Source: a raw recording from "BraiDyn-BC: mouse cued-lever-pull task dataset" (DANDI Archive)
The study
Mice expressing GCaMP6s in excitatory neurons were imaged across the dorsal cortex over 15 sessions while water-restricted and head-fixed, learning to pull a lever with the right forelimb within 1 s of a tone and hold it for water. The collection links cortex-wide activity to movement and learning.

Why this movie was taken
One of many routine recordings, not chosen for its content; training day 12, awake female VG1-GC#54 (VGluT1-Cre::Ai162, 124 days). Wide-field view through intact skull; population calcium, not single cells. Olfactory bulbs top, visual cortex bottom, left hemisphere left. Left panel: blue-excited fluorescence, fixed contrast. Right panel: blue minus violet dF/F against each pixel's 25th percentile in this clip, -5.9% (black) to +31.6% (white); brighter = more active; some vessel signal may remain. A 59.4 s excerpt, 199 frames, 9 raw frames averaged each (about 0.3 s). No scale. Tones (0.2 s): 3.9 s (pull too short, no water), 28.1 s (successful pull; water 28.5 s). Longest pull bouts: 4.0-6.4, 28.4-33.5 s; many shorter, also without tones. Main licking: 28.4-33.5 s. Body movement (2 s means) highest at 4-6 s, raised around 16-24 and 28-34 s.

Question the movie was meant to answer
Does cortical activity change around tones, pulls, licking, water or body movement, and where and when?

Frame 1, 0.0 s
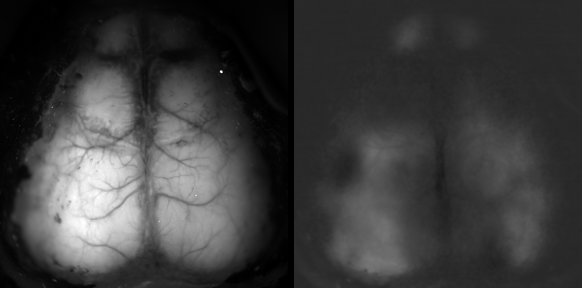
The dorsal cortex of this mouse is a pair of mirrored sheets of excitatory neurons that carry GCaMP6s. When these cells spike, calcium enters through voltage-gated channels, binds the sensor and raises its fluorescence; each pixel sums many cell bodies, dendrites and axons, and the slow sensor smears brief firing over roughly a second. Frontal motor areas, the somatosensory maps behind and lateral to them, retrosplenial cortex along the midline and visual cortex at the back are linked by callosal, cortico-cortical and thalamic loops. Because motor control is largely crossed, a right-forelimb pull should engage left forelimb motor and sensory cortex, but in other studies movement and arousal also recruit much of both hemispheres. The experiment asks how tone, pull, licking and water shape this activity after 12 days of training.

Now, almost 4 s before the first tone, the cortex is modestly and unevenly active. Signal lies above baseline in left parietal, probably somatosensory, and left posterior, probably visual, cortex (each near 9%), more weakly in right parietal and posterolateral cortex, and in the olfactory bulbs, more on the left, while frontal motor cortex and the midline stay near baseline. This is probably ongoing spontaneous activity, though small recent movements or residual blood signal could contribute.

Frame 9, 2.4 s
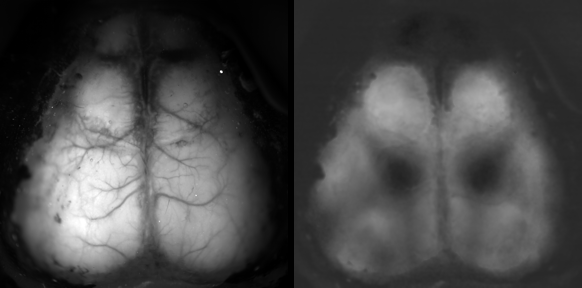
The cortex switches from posterior activity to a mirrored frontal and visual pattern before any tone, so this is internally driven or tied to an uncued movement. First the parietal, visual and bulb signals fade, and by 1.2–1.5 s much of posterior cortex is below baseline, deepest in a patch on each side that is probably hindlimb and trunk somatosensory cortex. Lateral frontal cortex starts to rise at about 1.2 s, while the rear is still low. By 2.1 s visual cortex has risen on both sides, and by 2.4 s activity fills frontal motor cortex, the midline and lateral cortex, as visual cortex partly subsides.

The symmetry suggests shared callosal, thalamic or neuromodulatory drive, perhaps a rise in arousal or preparation to move; no lever pull or lick is recorded yet and average body movement is not raised, so a small unrecorded movement is all that remains on the motor side. The somatosensory patches are lifted only to about baseline by the burst and stay far below their surroundings, perhaps through local inhibition or weak limb input, although residual blood signal could deepen the dip.

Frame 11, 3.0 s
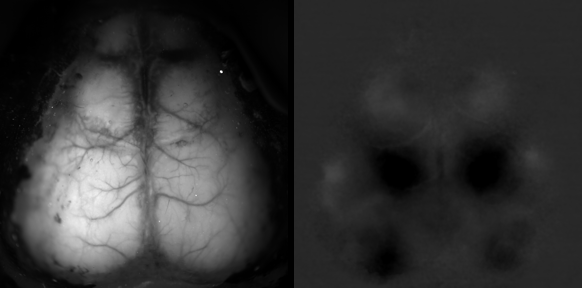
The burst collapses across both hemispheres within about 0.6 s, so the excitatory population has gone from shared firing to near quiet before the first tone. Frontal motor cortex loses most of its signal by 2.7 s and keeps only a faint lateral residue by 3.0 s, along with small lateral spots that are probably in face or whisker somatosensory cortex. The fall is quick for GCaMP6s, so firing probably dropped sharply on both sides. Withdrawal of a common thalamic or neuromodulatory drive, or recurrent inhibition after the burst, could do this.

The presumed hindlimb and trunk patches sink further, to the bottom of the scale, and posterior visual cortex follows, more deeply on the left. Because the patches fall along with frontal cortex instead of rebounding, inhibition driven by the frontal burst now looks less likely; a cortex-wide decline added to a local low fits better. A delayed blood response, incompletely removed, could exaggerate these dips.

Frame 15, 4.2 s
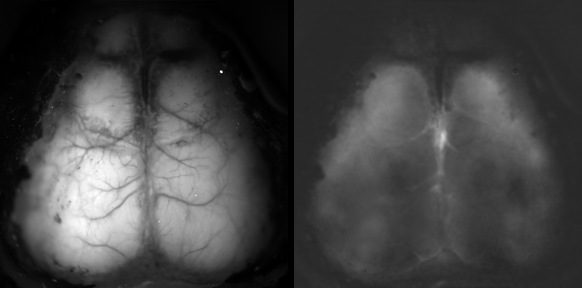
The cortex moves from a frontal burst opposed by posterior suppression to broad activity as the tone sounds and the pull begins. Lateral frontal motor cortex surges again on both sides at 3.3 s, before the tone, so the preceding quiet was only a brief trough. Visual cortex meanwhile sinks to the bottom of the scale, then jumps above baseline by 3.9 s. This rise coincides roughly with the tone, but 0.3 s frames cannot separate sound from movement onset.

By 4.2 s the presumed hindlimb and trunk patches have largely recovered, and activity extends from frontal into lateral, probably face and forelimb, sensorimotor cortex. Motor commands, limb feedback and arousal probably combine here, as body movement is near its peak. No clear left forelimb bias appears despite the right-limb pull. The bright midline follows the sagittal sinus and its branches, so it is probably residual blood signal or brain motion, not firing.

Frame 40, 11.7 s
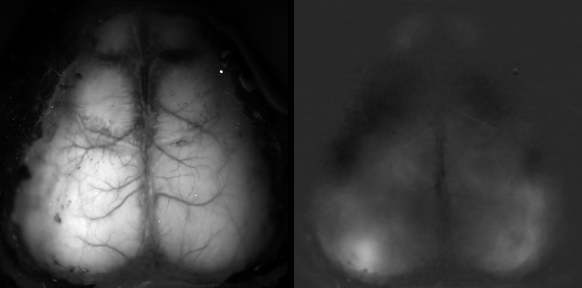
During the unrewarded pull, activity passes from frontal motor cortex to the body maps, then the cortex settles into a quieter state led by left visual cortex. At 5.4 s the presumed hindlimb and trunk patches, low before the tone, are strongly active on both sides. Limb and trunk feedback during the strongest body movement would explain this and supports their identity. A small left focus beside the patch may be forelimb cortex, but the right lateral cortex is also bright, so crossed control is not clearly isolated. The bulbs rise too, perhaps with sniffing.

By 6.6 s, as the pull ends, lateral frontal cortex is already back at baseline while somatosensory and visual signals persist. Frontal and lateral cortex bottom out near 8 s. Left visual cortex then flares alone, to about 22% at 8.7 s against 5% on the right; one-sided visual input or local spontaneous firing fits better than shared arousal. Short untoned pulls at 9.8 and 11.0 s are each followed by a small body-map rise, as limb feedback would predict. At 11.7 s frontal cortex dips again while visual cortex brightens, most on the left, without a tone. Delayed blood flow could deepen the first dip; an opposed frontal–visual state after movement is also plausible.

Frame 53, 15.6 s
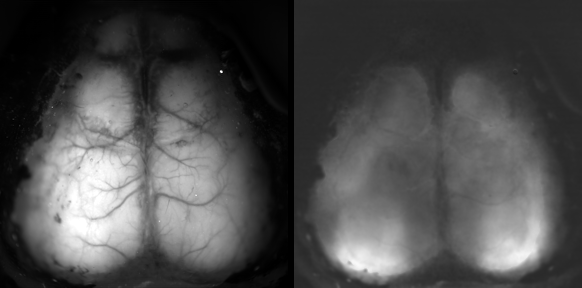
The cortex passes through a mostly left-sided visual burst and almost three seconds of suppressed body maps, then activates almost everywhere without a tone. Left visual cortex stays active throughout and reaches the top of the scale at 12.6 s, when the right reaches only about 12%; the right then falls below baseline by 13.5 s. Uneven visual input is one possible cause. The presumed hindlimb and trunk patches fall on both sides from 12.3 s, while lateral frontal cortex rises weakly. This resembles the pre-tone pattern, so it does not need a tone to follow; a recurring internal state, still waiting or readiness to pull could each produce it. By 14.4 s the low spreads into lateral somatosensory cortex and frontal cortex is no longer raised, which argues against frontally driven inhibition.

By 15.0 s the patches have largely recovered, too quickly for blood flow alone to explain easily. At 15.6 s frontal, somatosensory and especially visual cortex are active on both sides, but the bulbs only return to near baseline. The next recorded pull starts at 15.9 s, so this rise begins before it; arousal or preparation to move probably comes first, although smaller unrecorded movements could precede the lever.

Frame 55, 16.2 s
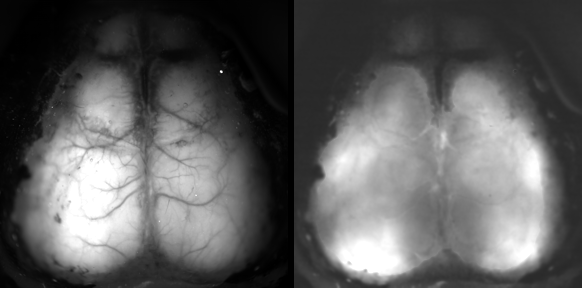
The cortex is recruited into a strong two-sided active state that spreads from visual areas into the body maps, without a tone but around an untoned pull recorded from 15.9 s. Visual cortex was already active at 15.6 s. By 15.9 s the lateral somatosensory bands, probably face and whisker cortex, brighten on both sides along with frontal motor cortex, and by 16.2 s they nearly match visual cortex. The presumed left hindlimb and trunk patch lags, still dimmer than its surroundings at 15.9 s, then fills in by 16.2 s, when the bulbs also rise faintly. Posterior midline cortex, probably retrosplenial, gains least.

This order suggests arousal raising visual cortex first, then limb feedback from the pull together with whisker and face input as body movement increases, perhaps with sniffing; whisking and breathing were not reported. Despite the right-limb pull, no left forelimb focus stands out. The midline sinus brightens again as at 4.2 s, which fits brain motion or blood signal with movement, though the regional cortical pattern does not follow vessels.

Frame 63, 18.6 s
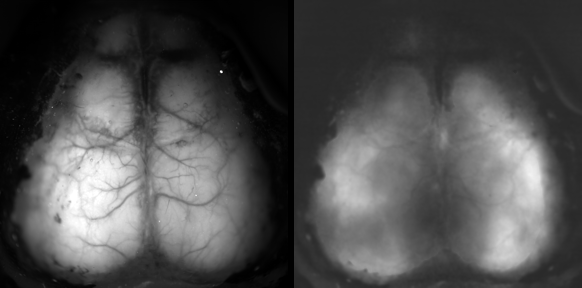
The active state contracts unevenly: left visual cortex and the body maps fade, while lateral somatosensory and right visual cortex persist. Medial left visual cortex falls first, from about 30% to 20% between 16.2 and 17.1 s, while its lateral core declines slowly, and the presumed hindlimb and trunk patches stand out on both sides, brighter on the right. The patches hold through 17.4 s, weaken from 17.7 s and dim clearly by 18.3 s, though the recorded pull ended at 16.9 s. Lateral bands, probably whisker and face cortex, outlast them, and on the left activity now sits in the more posterior part of the band. Right visual cortex recovers to about 27% at 18.0 s and exceeds the left (23% against 15%) by 18.6 s, so visual activity has changed side. Frontal cortex fades more gradually.

With body movement still raised, limb and trunk feedback followed by continued whisking or facial movement could explain the body-map order, but the movement record cannot identify body parts. Retrosplenial cortex sinks close to baseline while lateral cortex stays active, so the drive is not uniform; reduced input or local inhibition are possible. The midline sinus signal flickers between frames, strengthening the brain-motion reading.

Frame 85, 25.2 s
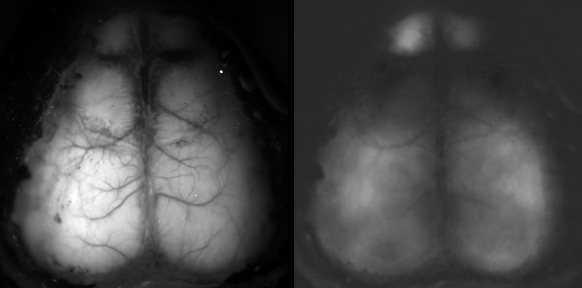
The cortex winds down from a movement-linked body-map state while the olfactory bulbs become active. The presumed hindlimb and trunk patches return on both sides by 19.8 s, with the untoned pull at 19.2–19.7 s, so their dimming at 18.6 s was a pause between bouts. Posterior visual and retrosplenial cortex are much weaker then. Most of the cortex dims by 20.7 s; the body maps and frontal cortex recover around the pull at 21.1–21.5 s, and visual cortex rises at 23.1 s during a third pull. Lateral frontal cortex falls to baseline by 24.0 s while the patches hold near 17%; by 25.2 s they have halved, leaving modest activity shared with lateral, probably whisker, cortex. Frontal drive thus probably falls before limb feedback once pulling stops at 23.4 s, although body movement stays moderately raised until about 26 s.

The bulbs, visible by 20.7 s and stronger on the left, stay bright as frontal cortex falls. Sniffing or odour input to VGluT1-expressing mitral and tufted cells could explain this, but their separation from frontal cortex argues against a single shared arousal drive.

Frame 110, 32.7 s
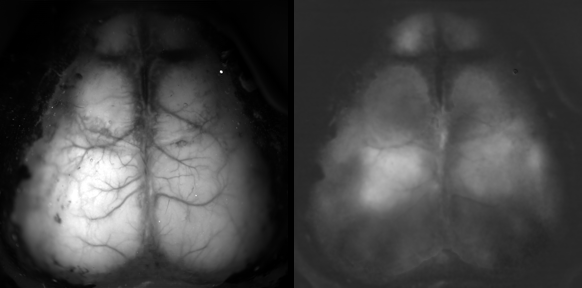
The cortex goes from a waiting pattern into a broad response to the rewarded trial, then settles into sustained body-map activity. As the earlier movement bout subsides, the presumed hindlimb and trunk patches fade by 27.6 s, when limb feedback should be weak, and the bulbs dim. Lateral frontal cortex meanwhile climbs from about 2% at 25.8 s to 6% at 27.6 s, before the tone, so expectation or readiness to pull may be building, although a brief lick at 27.4 s may contribute.

By 28.8 s, after tone and water, frontal motor, lateral and visual cortex, the patches and the bulbs are all active. Tone, pull command, licking and reward overlap too closely to separate. Frontal and visual activity then falls, with visual cortex near baseline by 32.7 s, while the body maps persist through pulling and licking, so sensory feedback probably outlasts the initial motor command.

The left body map is clearly stronger by 32.7 s (about 20% against 12%), the first sustained bias fitting a right-limb pull, although the region's centre looks more like hindlimb and trunk than forelimb cortex; asymmetric posture could contribute.

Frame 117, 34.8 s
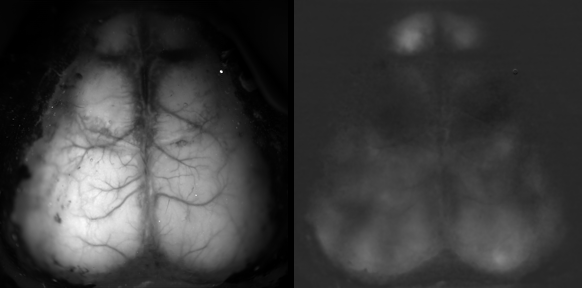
The cortex leaves its movement state as pulling and licking end, and activity passes from the body maps to visual cortex. The presumed hindlimb and trunk patches weaken on both sides by 33.3 s, around the end of the bouts at 33.5 s, are down to about 5–7% at 34.2 s and are nearly flat by 34.8 s. This fits loss of limb and orofacial feedback, with GCaMP6s decay stretching the fall. The left bias fades with them, so it belonged to the pulling and licking period, though the frames cannot separate limb feedback from posture.

Visual cortex, low during the bout, rises on both sides from about 34 s with a small focus in the right posterior part. Release from movement-related suppression or spontaneous activity could explain it. Frontal motor cortex slips just below baseline by 34.8 s, as it did after the unrewarded pull, so this dip probably follows movement offset rather than reward, although delayed blood flow may contribute. The bulbs stay bright, so they do not simply track licking; continued sniffing is plausible.

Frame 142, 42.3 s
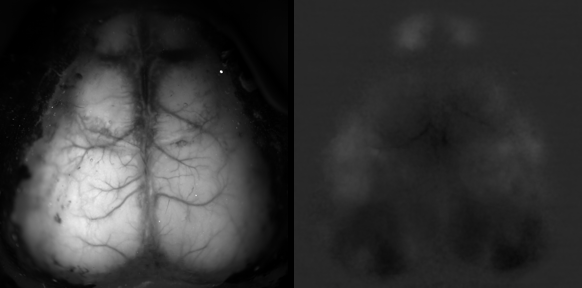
The cortex settles into a lower-activity state after the reward, broken by brief body-map activation around untoned pulls. Left lateral sensorimotor cortex rises at 36.0 s with weaker frontal activity, following a pull and licks at 35.5–35.9 s. Almost everything but the bulbs is quiet at 37.2 s, and by 38.4 s the presumed hindlimb and trunk patches and lateral cortex are moderately active on both sides, at about 8–9%, during a longer pull (37.3–39.0 s) with more licks. Visual cortex stays low then, and the body maps have largely faded by 39.9 s. Limb and orofacial feedback fits this timing, and the response is weaker than in the rewarded trial, as is body movement.

Right posterior visual cortex then forms a small active focus at 39.9–41.1 s, where one appeared at 34.8 s, while left visual cortex is first below and then near baseline. One-sided visual input or local spontaneous firing fits better than shared arousal; a brief left visual rise at 41.7 s follows another pull. By 42.3 s both visual areas are suppressed, so low movement does not always bring raised visual activity. The bulbs fade on their own slower course, perhaps as sniffing wanes. Dark vessel branches near the frontal midline suggest that residual blood signal contributes to the low there.

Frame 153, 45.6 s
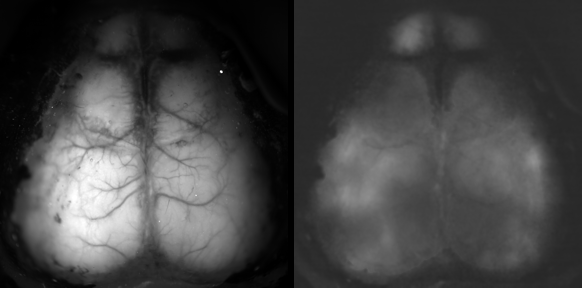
The cortex swings from a deep, shared trough into a broad untoned active state, this time led by the body maps and paced by short pulls at 43.3, 44.4 and 45.6 s. Visual cortex falls to the bottom of the scale on both sides at 42.9 s while neighbouring retrosplenial cortex is relatively spared, so the suppression has a regional edge rather than a vessel pattern. The presumed hindlimb and trunk patches then rise by 43.5 s, just after the first pull and with visual cortex still low, and stand out as mirrored foci at 44.4 s. They step up again after the second pull as lateral somatosensory cortex broadens by 45.0 s and visual cortex recovers, left first. Frontal cortex joins clearly only at 45.6 s, when the bulbs also brighten.

Limb feedback from the pulls, joined by whisking, sniffing and arousal as body movement becomes moderately raised, could explain this. The visual-first order near 16 s is therefore not a fixed sequence, and the late frontal rise argues against a strong frontal command starting this episode. The returning midline sinus signal suggests some brain motion or blood contribution.

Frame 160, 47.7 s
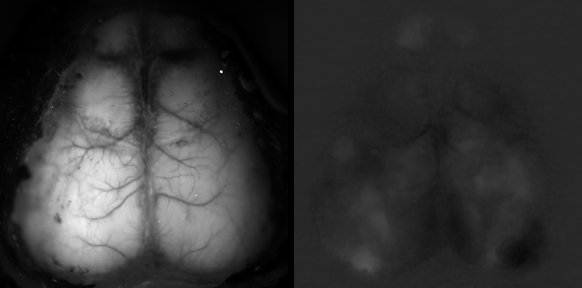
The cortex reaches the peak of its untoned active state, then shuts down from front to back. At 45.9 s the lateral somatosensory bands, probably whisker and face cortex, are brightest, just after the pull at 45.6 s, with frontal and visual cortex joining. Retrosplenial cortex stays weak. Frontal cortex is largely spent by 46.8 s and at baseline by 47.1 s, while mirrored foci in the posterior body maps persist. Sensory feedback outlasting frontal drive would fit, as in earlier bouts, with body movement moderately raised here. The midline sinus dims abruptly within 0.3 s of the pull, which suggests brain motion more than slow blood flow.

Visual cortex then splits: the right falls below baseline, while the left is still about 10% at 47.4 s and keeps a small posterior focus at 47.7 s. This reverses the asymmetry at 39.9–41.1 s, so a fixed optical difference is unlikely; one-sided visual input or local spontaneous firing is plausible. The bulbs fade alongside cortex this time, so their separation is not constant.

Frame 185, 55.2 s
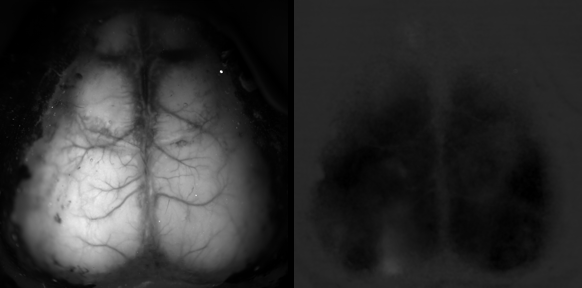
The cortex alternates between opposed states and brief pull-linked activity, falling twice into very broad lows. At 48.9 s the presumed hindlimb and trunk patches are suppressed while frontal, lateral and left posterior cortex are weakly active; after the untoned pull at 49.5–49.7 s activity spreads through the body maps. Right visual cortex then flares alone, to about 12% at 50.7 s against 2% on the left, before most activity fades by 51.6 s. Nearly the whole cortex is low at 52.2 s. At 52.5–52.8 s the patches approach the bottom of the scale as visual cortex lights up on both sides, joined by weaker frontal activity, and visual cortex then drops to the bottom by 54.0 s while retrosplenial cortex is spared. This echoes the pre-tone sequence at 2–3 s while body movement is low, supporting a recurring state linked to stillness or waiting. The patches recover to near baseline at 54.3 s, just after a pull.

The bulbs dim and brighten with the patches through 52.8 s, so sniffing and body movement may be coupled here. By 55.2 s the low again covers frontal, lateral and visual cortex, leaving a small left posteromedial focus. Shared loss of excitatory drive is plausible, though residual blood signal may deepen it.

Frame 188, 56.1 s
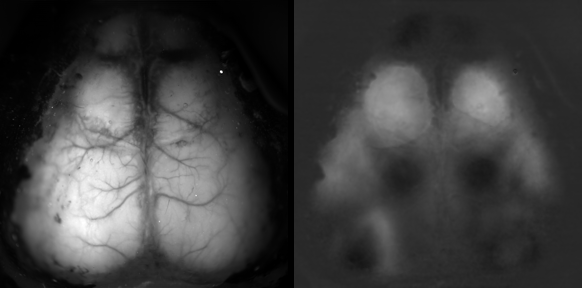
The cortex rebounds from this broad low into a strong, mirrored frontal burst, without a tone but with a brief pull recorded at 55.9 s. Part of left posterior visual cortex strengthens first, at 55.5 s, as frontal cortex returns to baseline. Frontal motor cortex is active on both sides by 55.8 s and dominates by 56.1 s at about 16%, when the lateral, probably face and whisker, bands join. The uncorrected fluorescence rises by the same amount over about 0.6 s, so synchronous firing fits better than blood flow. A motor command for the pull is plausible, with body movement above average, but the 0.3 s frames cannot show which came first, and a similar frontal burst at 2.4 s had no recorded pull.

The presumed hindlimb and trunk patches stay low as their surroundings recover, then lift from about −5% to near baseline as frontal cortex peaks, which again argues against simple frontally driven inhibition. The bulbs drop below baseline, so sniffing probably does not accompany this burst. Within left visual cortex, a medial strip is active beside a suppressed lateral zone, so the drive is local; a weak right focus dims slightly by 56.1 s.

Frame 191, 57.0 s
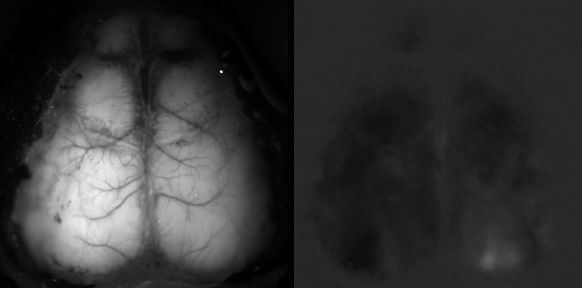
The frontal burst collapses on both sides and the cortex returns to a shared low, leaving one active focus in right posterior visual cortex. Frontal motor and lateral cortex lose much of their signal by 56.4 s; frontal cortex is near baseline by 56.7 s and below it by 57.0 s, so the common drive was brief. The frontal signal halves in about 0.3 s, near the fast end for GCaMP6s; in another GCaMP6s line half-decay averaged about 0.36 s with wide spread (PMC4177405). The uncorrected fluorescence falls just as steeply, so firing probably stopped sharply on both sides, with little contribution from blood absorption.

The presumed hindlimb and trunk patches rise slightly above baseline as frontal cortex fades, then join the low. They were suppressed before this burst began, so release from frontally driven inhibition is possible but not required.

Visual activity changes sides: the left medial strip fades while a right focus appears at 56.4 s, broadens and persists, near those seen at 34.8 and 39.9–41.1 s. Local spontaneous firing or one-sided visual input fits better than shared arousal.

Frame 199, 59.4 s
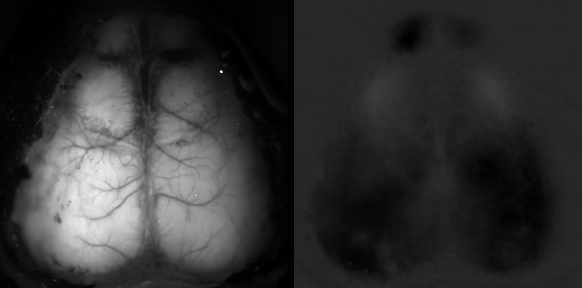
The cortex makes a weak body-map recovery, then drifts back toward its recurring opposed state: faint frontal activity with suppressed posterior and somatosensory cortex, without a tone. The presumed hindlimb and trunk patches rise about 2–3% above baseline on both sides at 57.6–58.2 s, while lateral visual cortex stays low. An untoned pull at 57.2–58.0 s, with raised body movement, would explain this through limb feedback, although the response is far smaller than in earlier bouts. The right visual focus dims, then returns at 58.2 s with a fainter left partner, so some shared visual drive is possible, but by 58.8 s the right is active alone while the left is at the bottom of the scale, which restores the one-sided reading.

By 59.1 s the body maps and left visual cortex have sunk as lateral frontal cortex begins to rise; by 59.4 s right visual cortex is low too, the mirrored frontal signal is still only about 2% and retrosplenial cortex is relatively spared. This repetition favours a shared internal state, although residual blood absorption may deepen the low. The bulbs fall too, more on the left, as during the frontal burst at 56.1 s; reduced sniffing or odour input is plausible, but breathing was not reported.

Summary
Excitatory neurons of both hemispheres are coupled by callosal, thalamic and neuromodulatory pathways, so their summed GCaMP6s signal shifts mostly in mirrored, regional patterns. Before any tone, frontal and visual cortex rose around low presumed hindlimb and trunk maps (2.4 s), then frontal cortex quietened (3.0 s) and surged again just before the tone. During the unrewarded pull, activity passed from frontal cortex to the body maps (4.2–6.6 s), then left visual cortex led a quieter state (8.7–12.6 s). An untoned active state began in visual cortex before a pull at 15.9 s and spread into the body maps (15–18 s). The rewarded trial recruited nearly all dorsal cortex (28.8 s); the body maps stayed active, strongest on the left (32.7 s), until movement ended. A weaker activation came with short untoned pulls at 43–46 s, then visual activity that changed side (47.4–50.7 s), two broad lows (52.2 and 55.2 s), a frontal burst beside a pull (56.1 s) and a faint frontal state over suppressed posterior cortex (59.4 s). Limb feedback and arousal probably drive much of this.

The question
The movie answers it partly. Cortical activity changes around both tone-and-pull episodes: frontal and lateral cortex are active at 4.2 s, body maps at 5.4 s, and most regions at 28.8 s. Body maps remain active through pulling and licking at 32.7 s, with a left bias, then fade by 34.8 s. They also rise by about 3% on average after untoned pulls, more than at shuffled times, and follow body movement over the whole clip (correlation about 0.8), so movement is the most consistent correlate. Two later sessions of this mouse show the same body-map rise with pulls. Movement does not explain everything: frontal cortex burst at 2.4 s with no recorded pull and no raised movement, and visual cortex often changed independently. Tone, pull, licking and water cannot be separated: there are two tones, one reward, 0.3 s frames and overlapping behaviour. One session also cannot show learning.

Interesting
1. Frontal activity recurs while the body maps are low (2–3.6, 13, 52.8, 55.8 s, faintly 59.4 s), although visual cortex varies. It precedes the first tone, appears with no tone at 13 s, and at 55.8 s accompanies a pull, so still waiting, readiness to pull or an arousal state could each explain it. In later sessions of this mouse the body maps were also often low just before tones. The recurrence is fairly secure; its cause is not, and residual blood signal may deepen the lows. Pupil and face video, more trials and a stronger haemodynamic correction could test it.

2. The olfactory bulbs follow the body maps more than frontal cortex (correlations about 0.65 and 0.2, with the same ordering in two later sessions): they stay bright as frontal cortex falls (25.2, 34.8 s), fade with cortex at 47.7 s, and drop during frontal activity (56.1, 59.4 s). Sniffing coupled to body movement, or odour input to mitral and tufted cells, may add a separate drive. Confidence is moderate for the dissociation, low for the cause; breathing recordings and controlled odour delivery would test it.

3. Visual activity becomes one-sided and changes side: left at 8.7 and 12.0–14 s, right at 18.6 and 39.9–41.1 s, left at 47.4 s, right at 50.7 and 57.0 s. Uneven visual input, eye movements or local spontaneous firing could explain it. The reversals are convincing, the largest being 15–20% dF/F, and one-sided visual activity also occurs in this mouse's later sessions. Eye tracking, recordings in darkness and retinotopic mapping could distinguish the causes.

